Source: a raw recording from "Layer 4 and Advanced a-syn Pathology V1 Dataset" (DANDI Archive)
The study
Alpha-synuclein preformed fibrils, which seed Lewy-like aggregates, were injected into mouse primary visual cortex (V1). Neuronal calcium was then imaged in vivo, in layer 4 at 3-6 months after injection and, in another mouse line, at an advanced stage.

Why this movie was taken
It is one of many runs collected to follow V1 activity; nobody chose it for what it shows. Live Scnn1a-Cre:GCaMP8s mouse 1778, 3 months after injection, 400 µm deep; whether it got fibrils or was a control is not stated. GCaMP8s, mainly in layer 4 excitatory neurons, brightens when they fire; it does not label aggregates. The run is labelled DG, read as drifting gratings; stimulus times are not stored. Left: fluorescence, fixed contrast. Right: same field, dF/F above each pixel's 30th percentile in this clip, black 0% to white +67%; fine speckle is noise, embossed edges are tissue motion. Two-photon, single plane, 10 Hz; four raw frames averaged per movie frame (0.4 s), so fast events are blurred. Excerpt of raw frames 607-1206 of 1500, 0-59.6 s, rigidly aligned, smoothed. Bleaching uncorrected; scale unknown; view may be rotated or mirrored.

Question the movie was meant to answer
Which neurons in this field change in calcium signal during the visual stimulation run, when, and how are those changes distributed over cells and time?

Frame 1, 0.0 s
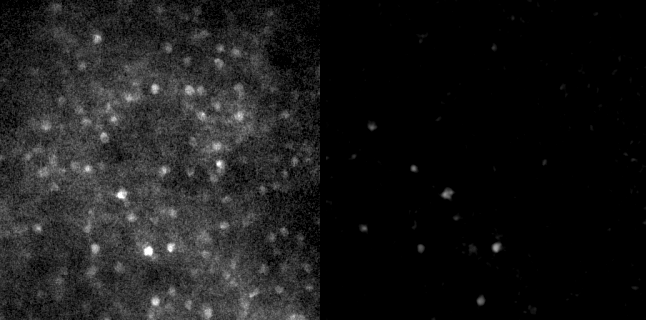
These are mainly layer 4 excitatory neurons in the visual cortex of a living mouse, their cell bodies scattered through a dim haze that probably comes from GCaMP-filled dendrites, axons and out-of-focus cells. Layer 4 is a main cortical target of visual thalamic axons. Thalamic and recurrent cortical excitation drive these cells to spike, while local inhibition keeps firing sparse. Spikes open voltage-gated calcium channels, and calcium binding brightens GCaMP8s; the signal then decays as pumps and buffers clear the calcium. In mouse V1 generally, drifting gratings recruit different subsets of cells according to orientation, direction and receptive field position. The wider study asks whether seeded alpha-synuclein pathology alters this activity, but aggregates are unlabelled and this animal's treatment is unknown.

As the excerpt opens mid-run, activity is sparse: roughly eight somata, mostly in one half of the field, stand above their own baselines, while most visible neurons are near theirs. The brightest soma shows little dF/F, so its brightness probably reflects high indicator content or sustained calcium rather than a fresh response. The larger signal in the close-up comes from another bright soma that is modestly elevated. Without stimulus times, grating-evoked and spontaneous firing cannot be separated, and one frame cannot show whether these signals are rising or decaying.

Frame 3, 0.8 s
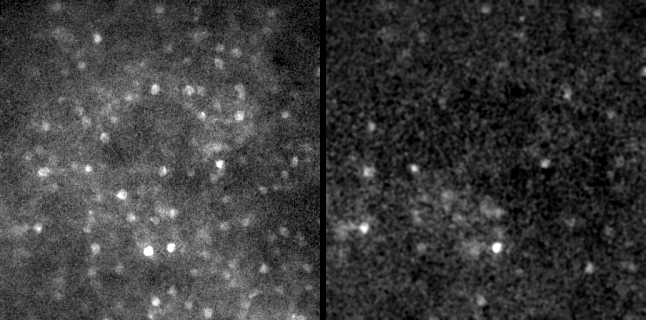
A subset of neurons is entering a calcium rise while weaker activity spreads through the surrounding neuropil. The bright soma beside the steadily brightest cell reaches the top of the dF/F range within 0.4 s and stays there, so its modest signal at the start was the early part of a rise. Sustained or burst spiking probably admits calcium faster than pumps clear it. A second soma near the opposite edge of the active region also climbs, with diffuse signal beside it, and a few scattered cells join them. The bright soma that was modestly raised at the start hardly changes its own fluorescence; it merely stands out less as the haze comes up around it, so its firing need not have slowed.

The haze rises across the whole field, most clearly around the active cells. Synchronous low-level activity in GCaMP-filled dendrites and local axons could cause this, perhaps through shared visual or arousal-related input. The somata stay in place and keep or gain contrast, so a depth shift is a poor explanation. A grating onset is possible but untestable here.

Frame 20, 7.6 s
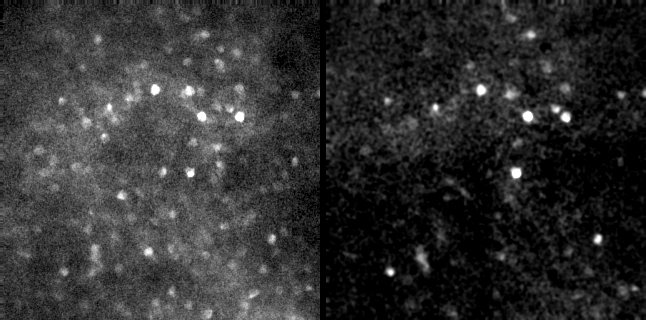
Calcium activity passes to a different subset of neurons. The two strongest somata from the previous note fade over several seconds, as expected if firing slows and calcium is cleared, while a soma across the field flares near 3.2 s and weakens by 4 s. Tissue motion then smears the field around 5.2 s, probably because the animal moved. One already visible soma in the upper arc brightens during this motion and stays high. By 7.6 s two neighbours in the arc and one cell below it have joined it near the top of the dF/F range, along with a few scattered cells.

The arc cells stay round and in place, which favours real spiking, perhaps from a shared grating preference or movement-related arousal, which raises V1 gain in other studies. Elsewhere, neuropil falls to baseline or below, the steadily brightest soma dims and other cells vanish. A tilt or depth shift probably explains part of this, so those losses cannot be read as silencing.

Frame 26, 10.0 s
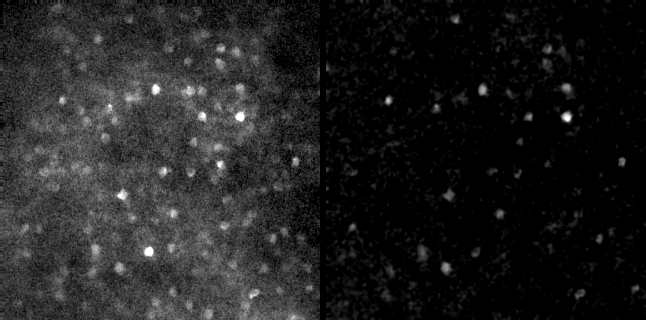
The coordinated calcium rise breaks up as its cells drop out at different rates. The cell below the arc is still near the top of the range at 8.0 s, falls sharply by 8.4 s and is almost at baseline by 9.2 s. One arc cell follows over about a second, another settles at a modest level, and the arc cell at one end stays high throughout. Because the cells share one indicator, this spread probably reflects continued spiking in some and an early stop in others, although buffering and indicator content also vary.

Few cells replace them. A soma near the cell below the arc rises at 8.4 s and then fades, while another in the opposite half builds to a moderate level by 9.2–9.6 s.

Neuropil fluorescence falls by about 14% across the whole field at 8.0 s, within 0.4 s, and stays near or below baseline. The pattern of somata does not change at that step, as it did during the movement at 5.2 s, so a loss of shared synaptic drive is likelier than resettling tissue, although a change in light collection cannot be excluded. The steadily brightest soma regains its fluorescence by 8.4–9.2 s without exceeding its own baseline, so its earlier dimming probably came from the movement.

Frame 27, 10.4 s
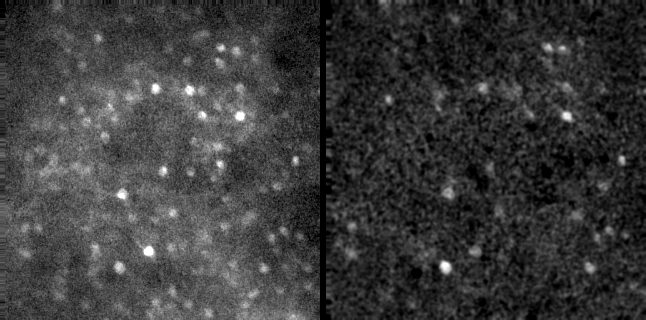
Shared neuropil activity probably returns, with a few neurons firing on top of it. The neuropil, at or below baseline at 10.0 s, rises across nearly the whole field within 0.4 s. The somata keep their places and most keep their contrast, so a fast, shared excitatory input to dendrites and local axons fits better than an abrupt return in depth. Somata respond unevenly: some are lost in the raised haze and others appear. One soma in the upper part of the field is bright in fluorescence yet shows only weak dF/F, so it has mostly returned to its usual level rather than begun a new response.

The most convincing activity is local. The persistent arc cell, already strong, remains elevated and round but eases slightly, as expected if its firing slows. Another, beside a very bright but little-changed cell, climbs from moderate to near the top, probably on fresh spikes. Two adjacent somata at the field's margin also rise, more weakly.

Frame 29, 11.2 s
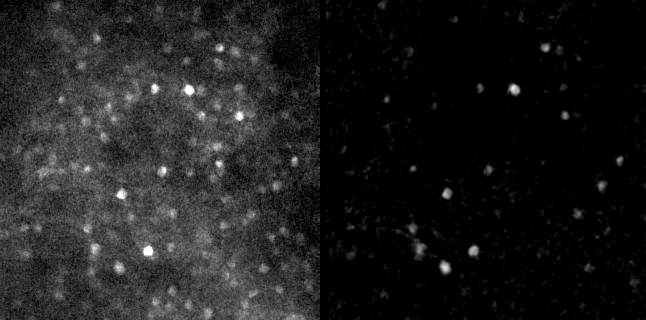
A small set of neurons is now firing while the shared neuropil signal collapses. One soma in the upper arc goes from near baseline to near the top of the dF/F range by 10.8 s and stays high at 11.2 s, a fast rise and hold that suggests a burst or continued spiking. The steadily brightest cell also climbs clearly above its baseline, so it can respond and is not simply indicator-rich; its persistently active neighbour stays high. The persistent arc cell falls from a high to a modest level, two cells toward one margin peak at 10.8 s and ease, and a few weak somata join by 11.2 s.

Neuropil drops from above to at or below baseline within 0.8 s, losing about 15% of its fluorescence, while these somata stay compact. The haze was therefore transient, which suits a short wave of shared synaptic activity in dendrites and local axons. The opposite behaviour of the somata makes local spiking their likelier cause.

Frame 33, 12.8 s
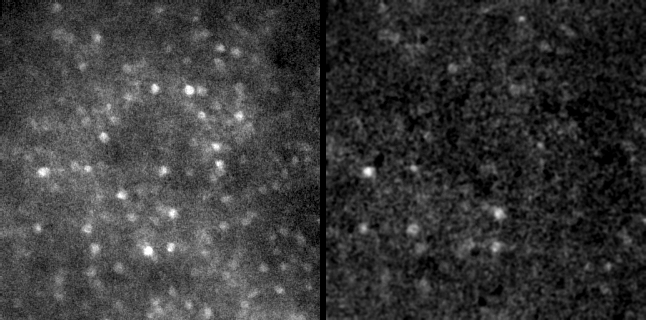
Calcium activity hands over from one set of neurons to another as the shared neuropil signal recovers. The upper-arc soma and the steadily brightest cell fall most of the way toward baseline within about 0.8 s, and another centrally placed cell drops mostly within 0.4 s, as expected when spiking stops and calcium is cleared. The brightest cell's neighbour fades last, after 12.4 s, so it probably fired longer. A soma near the centre of the active region reaches near the top of the range by 12.0–12.4 s and then eases. A cell near the margin climbs steadily to 12.8 s, and a weaker one appears beside the brightest cell.

The neuropil rises first in patches, then across the field over about a second. That gradual build suits spreading synaptic activity, but a slow depth drift would also fit: one soma on the arc's flank regains fluorescence with little dF/F, and the climbing marginal cell has a dark notch beside it, so displacement may enlarge its rise.

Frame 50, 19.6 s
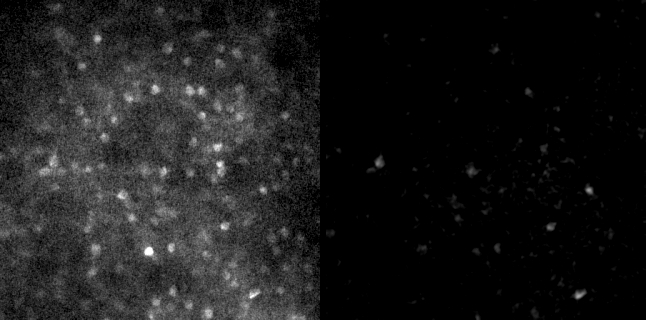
Layer 4 firing recruits a new, broader set of neurons, then gives way to diffuse activity before the shared signal collapses. From 14.0 to 15.2 s, two adjacent upper-arc somata, a flank pair, a small soma in the opposite half and the steadily brightest cell with its neighbour rise together. Shared visual or arousal-related excitation could recruit them. The arc pair fades over the next two seconds, with one soma near baseline by 17.6 s, while the flank pair and small soma persist, probably because they keep spiking. The set of cells in focus has also changed gradually since about 11 s, so slow depth drift may add to the longest of these elevations. At 17.2 s the neuropil is at its highest so far; by 18.0–18.4 s a central soma and the brightest cell rise again.

By 19.6 s nearly the whole field has sunk below baseline over about a second, although most somata remain visible. No movement or sudden change in the pattern of somata accompanies this, so waning shared synaptic drive is the likelier cause. One soma does appear in the notch seen beside the marginal cell at 12.8 s, from a small focal change or from firing out of step with the neuropil.

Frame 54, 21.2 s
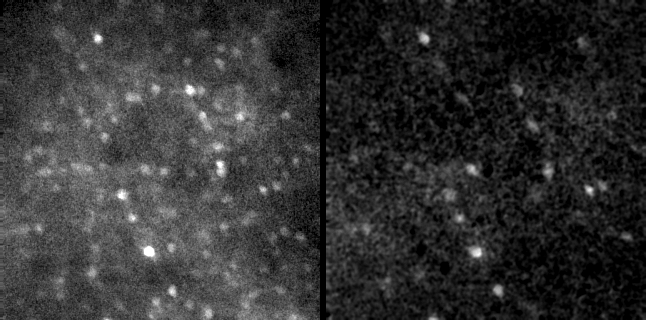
The shared neuropil signal returns, and several layer 4 neurons brighten with or just after it. The field stays below baseline through 20.4 s, then the neuropil recovers almost everywhere within 0.4 s. Most somata keep their places and contrast, so a synaptic volley reaching dendrites and local axons across the field is a better account than an abrupt return in depth. A few somata that had stood out during the dark phase, including the one in the marginal cell's notch, fade by 21.2 s; they may have fired out of step with the rest, or a small focal change may be superimposed.

The steadily brightest cell is a good candidate for real spiking: it climbs well above its own baseline at 20.8 s and further by 21.2 s, staying compact. An isolated soma above the arc and another below the brightest cell also strengthen by 21.2 s, as continued firing would produce. The lower soma of a stacked pair and a cell beside the arc brighten at 20.8 s and are already easing, as after a brief burst. The central soma's rise is less certain because a neighbour beside it dims.

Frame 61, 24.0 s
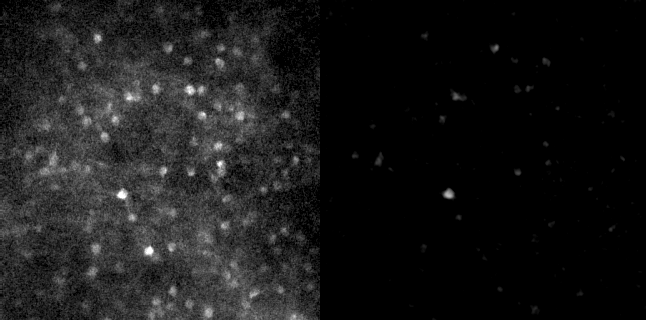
Calcium activity narrows from several neurons to one strong responder as the shared neuropil signal collapses. The cell below the steadily brightest one climbs to its peak by 22.0 s and is almost at baseline by 23.2 s, so its firing probably stopped and calcium was cleared. The brightest cell itself eases by 22.0 s, holds a modest level, then returns to baseline by 23.6 s. One arc soma is near the top at 22.8 s, about halfway down at 23.2 s and weak by 24.0 s, which suggests a brief burst.

A bright soma between the brightest cell and the arc, the one modestly active at the very start, does the opposite: it peaks at 23.6 s and remains high, which favours its own continued spiking over a shared field change.

Neuropil stays raised through 22.8 s, falls at 23.2 s and is below baseline across the field by 24.0 s, some 17% down. The pattern of somata barely changes, so a loss of shared synaptic drive is likelier than a depth shift. This low comes about 4 s after the previous one, near 20 s, itself two such intervals after the one near 12 s. Spacing like that could reflect a repeating stimulus, but stimulus times are unknown.

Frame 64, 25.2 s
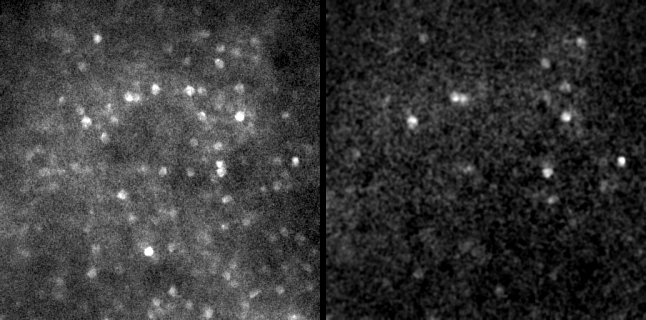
Firing passes from one dominant neuron to a distributed set of layer 4 cells as the shared signal recovers. The strong responder of 24.0 s weakens within 0.4 s and is near baseline by 25.2 s, as expected if its spiking slowed and calcium was cleared. Two cells, one on the arc's flank and one near the far margin, rise by 24.4 s, while most neuropil is still below baseline, and stay high, so their own spiking is the likelier cause. In a touching arc pair, one soma brightens first and its partner catches up by 25.2 s. On the opposite flank, the cell that stayed high around 8–10 s climbs late and steeply. In a stacked pair below it, both somata rise by 24.8 s, but only the lower remains strong. These staggered time courses suggest overlapping recruitment, perhaps by a shared visual drive.

Neuropil recovers over about a second, starting with a central patch. Spreading synaptic activity fits this, since there is no abrupt change in which somata are in focus. The set of visible cells has, however, been changing gradually since about 19 s, so slow depth drift may enlarge some of the new signals.

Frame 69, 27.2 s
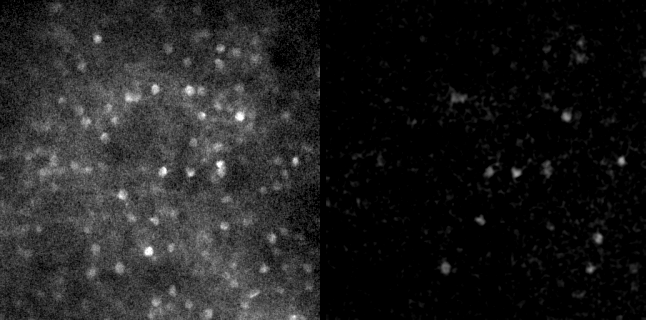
The distributed layer 4 response winds down, and a weaker set of neurons takes over. The touching arc pair and the early-rising flank cell peak by 25.6–26.0 s. The pair then fades to a faint smear and the early flank cell reaches baseline by 27.2 s, as expected if spiking stopped and calcium was cleared. The late-climbing cell on the opposite flank and the far marginal cell decline more slowly and remain modestly elevated, perhaps because they still fire. In the stacked pair, the lower soma loses its lead and the upper one briefly brightens at 26.4 s.

Two central somata emerge from 26.0 to 26.8 s and persist, while several scattered cells away from the arc rise, two of them most strongly at 26.8 s. Neuropil declines from 25.6 s, then drops almost everywhere at 27.2 s while the somata keep their pattern. Waning shared synaptic drive therefore fits better than a depth shift. With lows also near 12, 20 and 24 s, the neuropil is falling into a rhythm of about 4 s, as repeated stimulus presentations might impose.

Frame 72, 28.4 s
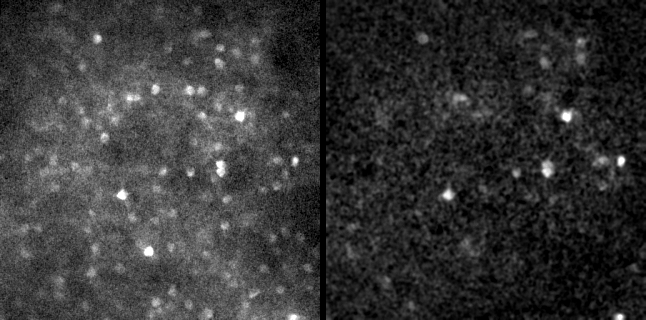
Layer 4 calcium activity concentrates in a few neurons, three of which begin rising before the shared neuropil signal returns. While the neuropil stays below baseline, the late-climbing flank cell and the far marginal cell, which had only been waning, climb again by 28.0 s. A soma below the central pair emerges at 27.6 s; it is the strong responder of 24.0 s, active again after about two seconds at baseline. All three are near the top of the range at 28.4 s. Their head start favours renewed spiking over a field-wide change. The stacked pair stays weak until 28.0 s, then both somata brighten within 0.4 s, perhaps in a short burst.

The scattered newcomers of 27.2 s mostly fade by 27.6–28.0 s, while the two central somata decline more slowly, one nearly to baseline. Slowed firing and calcium clearance explain this simply.

Neuropil recovers almost everywhere within the last 0.4 s, with the somata in the same places and focus, so shared synaptic drive is the likelier cause. The raised haze adds to the stacked pair's jump but is too weak to account for most of it.

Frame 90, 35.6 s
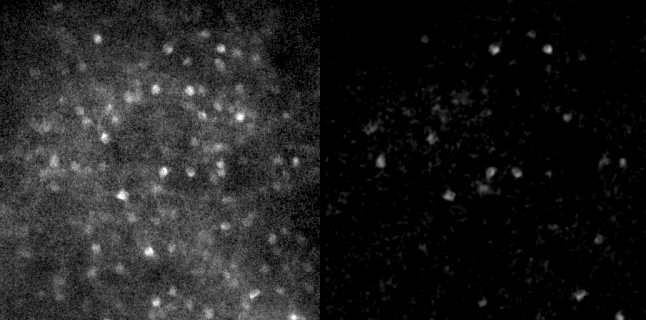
Two layer 4 neurons probably keep firing for several seconds while others join them briefly. The late-climbing flank cell and far marginal cell stay strong from 28.4 to 34.0 s, although both dip for moments and the neuropil sinks around 30 to 31.2 s. GCaMP8s usually decays much faster, so repeated spiking must be replenishing their calcium. The soma below the central pair instead peaks at 28.4 s and is back at baseline by 30 s, the course of a single burst. The stacked pair fades by 30.4–30.8 s and is strong again at 32.0 s, which suggests separate bursts; its lower soma declines last. A soma beside the steadily brightest cell jumps from baseline to near the top within 0.4 s at 30.4 s, is near baseline by 32.0 s and returns more weakly at 34.4 s. Above the flank, activity passes between two neighbours around 33.2 s.

By 35.6 s the sustained cells are weak and the neuropil is below baseline. Less shared drive may explain the neuropil, but here the pattern of somata also changes: the central pair and the soma below it reappear together, which points to a small focal shift as well.

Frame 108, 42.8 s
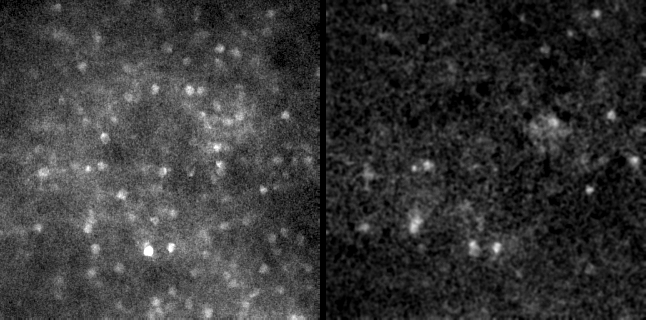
Layer 4 calcium activity passes through several small groups of neurons, with one cell probably firing repeatedly. As the central group seen at 35.6 s mostly fades, two neighbouring somata some way from the brightest cell become strong at 36.4 s, within 0.4–0.8 s. One wanes from 38.0 s; the other stays elevated through 41.6 s, longer than a single GCaMP8s transient would usually last. Other responses are shorter: a soma above the arc peaks at 38.0 s, and a central cell rises at 40.4 s and fades by 41.6 s. A marginal cell is strong at 40.4 s and declines slowly.

The steadily brightest cell dims from 37 s, even when neuropil rises at 38.0 s, then climbs by 41.2–41.6 s; its neighbour joins by 42.8 s. Renewed spiking is likely, but the set of cells in focus changes gradually from about 36 to 39 s, so slow depth drift probably contributes to the dimming.

Neuropil reaches another low at 40.0 s, in step with its earlier 4 s spacing. On the arc's flank, a soma and a surrounding diffuse patch build from about 40.4 s and peak at 42.8 s. Local dendrites and axons, or cells out of focus, could produce that halo, perhaps brought closer to focus by the drift. Its fast growth still suggests activity.

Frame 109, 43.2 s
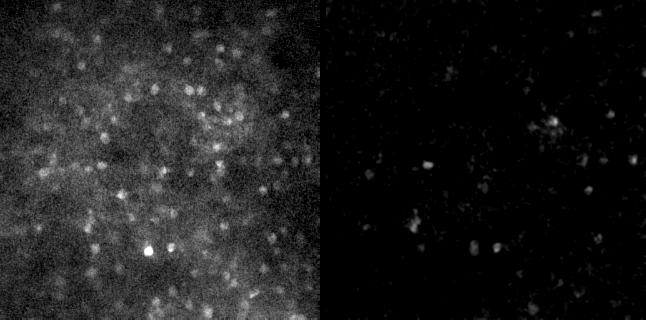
The layer 4 cells recruited by 42.8 s mostly stay elevated but weaken together as the shared neuropil signal collapses. Neuropil falls from above baseline to below it almost everywhere within 0.4 s. The steadily brightest cell and its neighbour both dim but remain compact, and the elongated signal to one side of them is still above baseline. Calcium left from earlier spikes, or continued firing at a lower rate, could sustain them.

In the touching pair above, the smaller soma nearly returns to baseline while its partner stays elevated, so their firing may have diverged. The flank soma also holds, while its halo shrinks to patches that still exceed the surrounding neuropil. That supports a local source for the halo.

The fall is about as fast and as widespread as those before it, and comes close to the same 4 s schedule. Very few somata change their contrast with the tissue around them, so waning shared synaptic drive is likelier than a depth shift; a common change in light collection remains possible. Much of the dimming of the active cells may simply be the loss of haze overlapping them.

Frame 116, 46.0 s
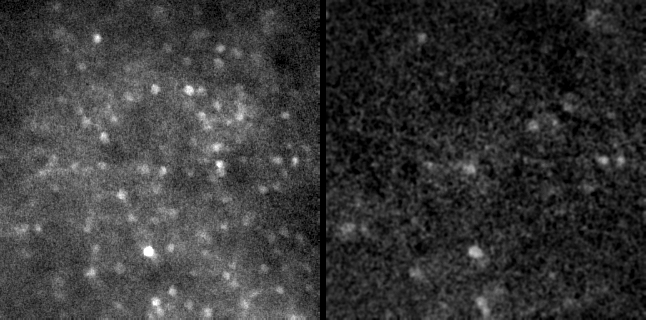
Layer 4 activity changes hands through a low in the shared neuropil signal and its return. Neuropil sinks further by 44.0 s while a few compact somata stand out weakly near the centre, then recovers in steps from 44.8 s. There is no abrupt change in the pattern of somata, so these weak central signals could be brief firing made visible by the loss of haze, or a small focal change. The elongated signal fades after 44.0 s, as expected if firing stopped. The flank halo disappears at 44.0 s while two somata there persist, then diffuse signal returns with the neuropil, which suits locally driven dendrites and axons.

The better candidates for spiking follow their own courses. One marginal cell is elevated by 44.8 s and stays so through the weaker neuropil at 45.2–45.6 s, until a neighbour joins it at 46.0 s. Two touching somata near another margin peak around 44.8–45.2 s and fade. The steadily brightest cell climbs from near baseline to its highest level here at 46.0 s while its neighbour falls to a low level, which suggests separate firing. A central soma also rises at 46.0 s, but so does the neuropil across the field, so shared excitation or overlapping haze may contribute.

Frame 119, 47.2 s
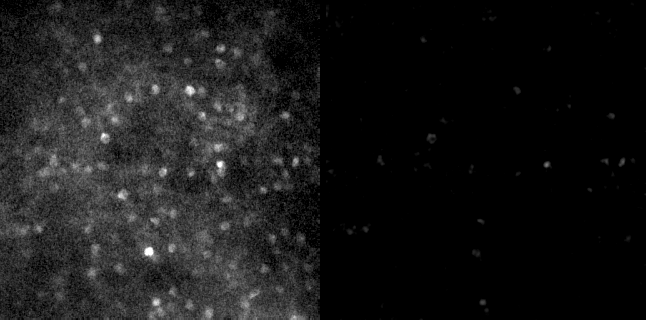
Layer 4 activity weakens along with the shared neuropil signal. Neuropil declines from 46.4 s and is below baseline nearly everywhere by 47.2 s. The steadily brightest cell eases over the same frames and drops to a weak signal by 47.2 s. The central soma, smeared with diffuse signal beside it at 46.4 s, fades sooner. Slower spiking, calcium clearance and waning synaptic drive would fit this gradual loss, which reaches its low about 4 s after the previous one.

A ring-shaped soma stands out on the arc's flank at 47.2 s. GCaMP typically stays out of the nucleus, so a ring is what a cell cut through its middle shows at rest or when its cytoplasmic calcium rises. Its own fluorescence hardly changes from 46.0 s while the haze around it falls, so there is no good evidence that it has just fired or just come into focus.

The best candidate for spiking is a bright soma on the opposite flank, the upper of the stacked pair, which rises by 46.4 s, strengthens at 46.8 s and stays compact above baseline as the field falls. A soma beside the brightest cell appears only at 46.4–46.8 s, as a short burst would produce.

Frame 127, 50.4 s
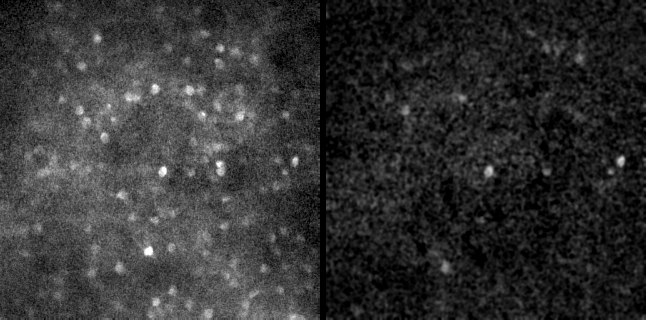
Layer 4 moves from a quiet state to a small set of active neurons as the shared neuropil signal returns. The upper soma of the stacked pair falls to near baseline within 0.4 s as the field sinks at 47.6 s, and the ring-shaped soma fades over the next second. Two isolated somata are prominent at 48.4 s, but the lower one vanishes by 48.8 s, as after a short burst or a passage through focus. Neuropil stays below baseline until 48.4 s, one of the longest lows so far, although most somata remain visible and in place. The quiet is therefore better explained by low shared drive than by displaced tissue.

One marginal cell strengthens at 48.8 s, nears the top of the range by 49.2 s and stays high, probably because repeated spiking replenishes its calcium; its neighbour rises only modestly. A central soma starts as a faint ring and climbs over more than a second to a strong, compact signal at 50.4 s, as building firing would produce. A cell near the steadily brightest one joins last, while the brightest cell itself stays near baseline.

Neuropil recovers over about 1.6 s, earlier in the half containing the arc. Spreading synaptic activity could explain this. Slow depth drift is also under way and may raise some of the new signals.

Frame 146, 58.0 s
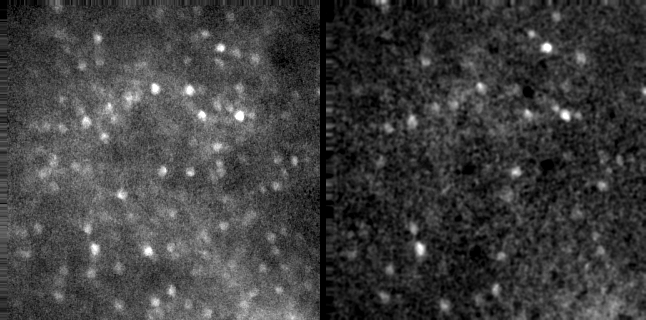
Two marginal neurons probably fire repeatedly while other layer 4 cells respond more briefly, before movement shifts the plane again. The marginal cell from 50.4 s remains elevated through 56.8 s, and a neighbour that strengthens by 52.0–52.8 s outlasts it in strength, nearing the top of the range from 55.6 to 56.8 s. Both stand out at 52.8 s, when neuropil is close to baseline over much of the field outside the arc region, which favours their own spiking.

The central soma climbs to the top of the range at 50.8 s, fades within a second, vanishes at 52.8 s and partly returns. The steadily brightest cell is raised at 51.6 s but not at 52.8 s. An arc soma is near the top at 55.6 s and weak by 56.8 s, as a burst and calcium clearance would produce. A cell below the brightest one and the early flank cell are also strong around 56 s, so recruitment is briefly broad.

At 58.0 s the brightest cell and stacked pair fall below their usual brightness, a soma between the central soma and that pair emerges, and alignment leaves blank edges. This points to displacement over silencing. The two neighbouring somata active at 36.4 s also return; the brighter builds over about 1.5 s, so firing may join displacement in raising it.

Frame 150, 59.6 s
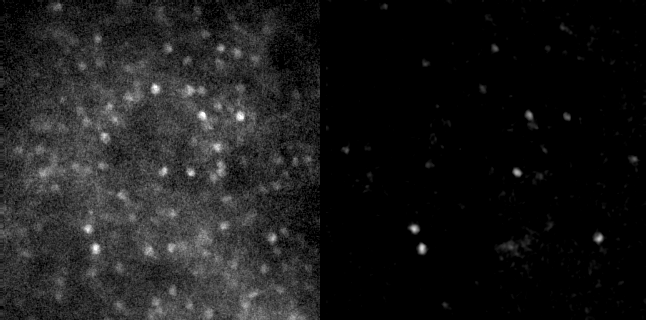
Several layer 4 neurons strengthen while the tissue stays displaced, then keep elevated calcium as the shared signal collapses. The brighter of the two neighbouring somata first strong at 36.4 s, already near the top of the range at 58.0 s, stays strong, and its partner catches up by 59.2 s. A marginal cell on the other side climbs over the same period. Several cells may be firing repeatedly, although displacement may have raised their baselines. The two marginal neurons that dominated until 56.8 s fade to baseline by 59.6 s. An isolated soma above the arc fades by 58.8 s, as a brief burst or passage through focus would produce.

The steadily brightest cell keeps dimming to the end, as it did during the earlier movement, so the tissue has probably not returned to its usual depth. The soma between the central soma and stacked pair keeps rising to 58.8 s and persists at 59.6 s, so spiking may contribute to it as well as displacement.

Neuropil loses about 16% of its fluorescence almost everywhere in the last 0.4 s, close to the 4 s schedule of its earlier lows, and the surviving somata dim too. A shared loss of synaptic drive is possible, though a change in light collection would look similar. A diffuse patch below centre, strongest at 59.2 s, partly survives, so a local dendritic or axonal source is possible.

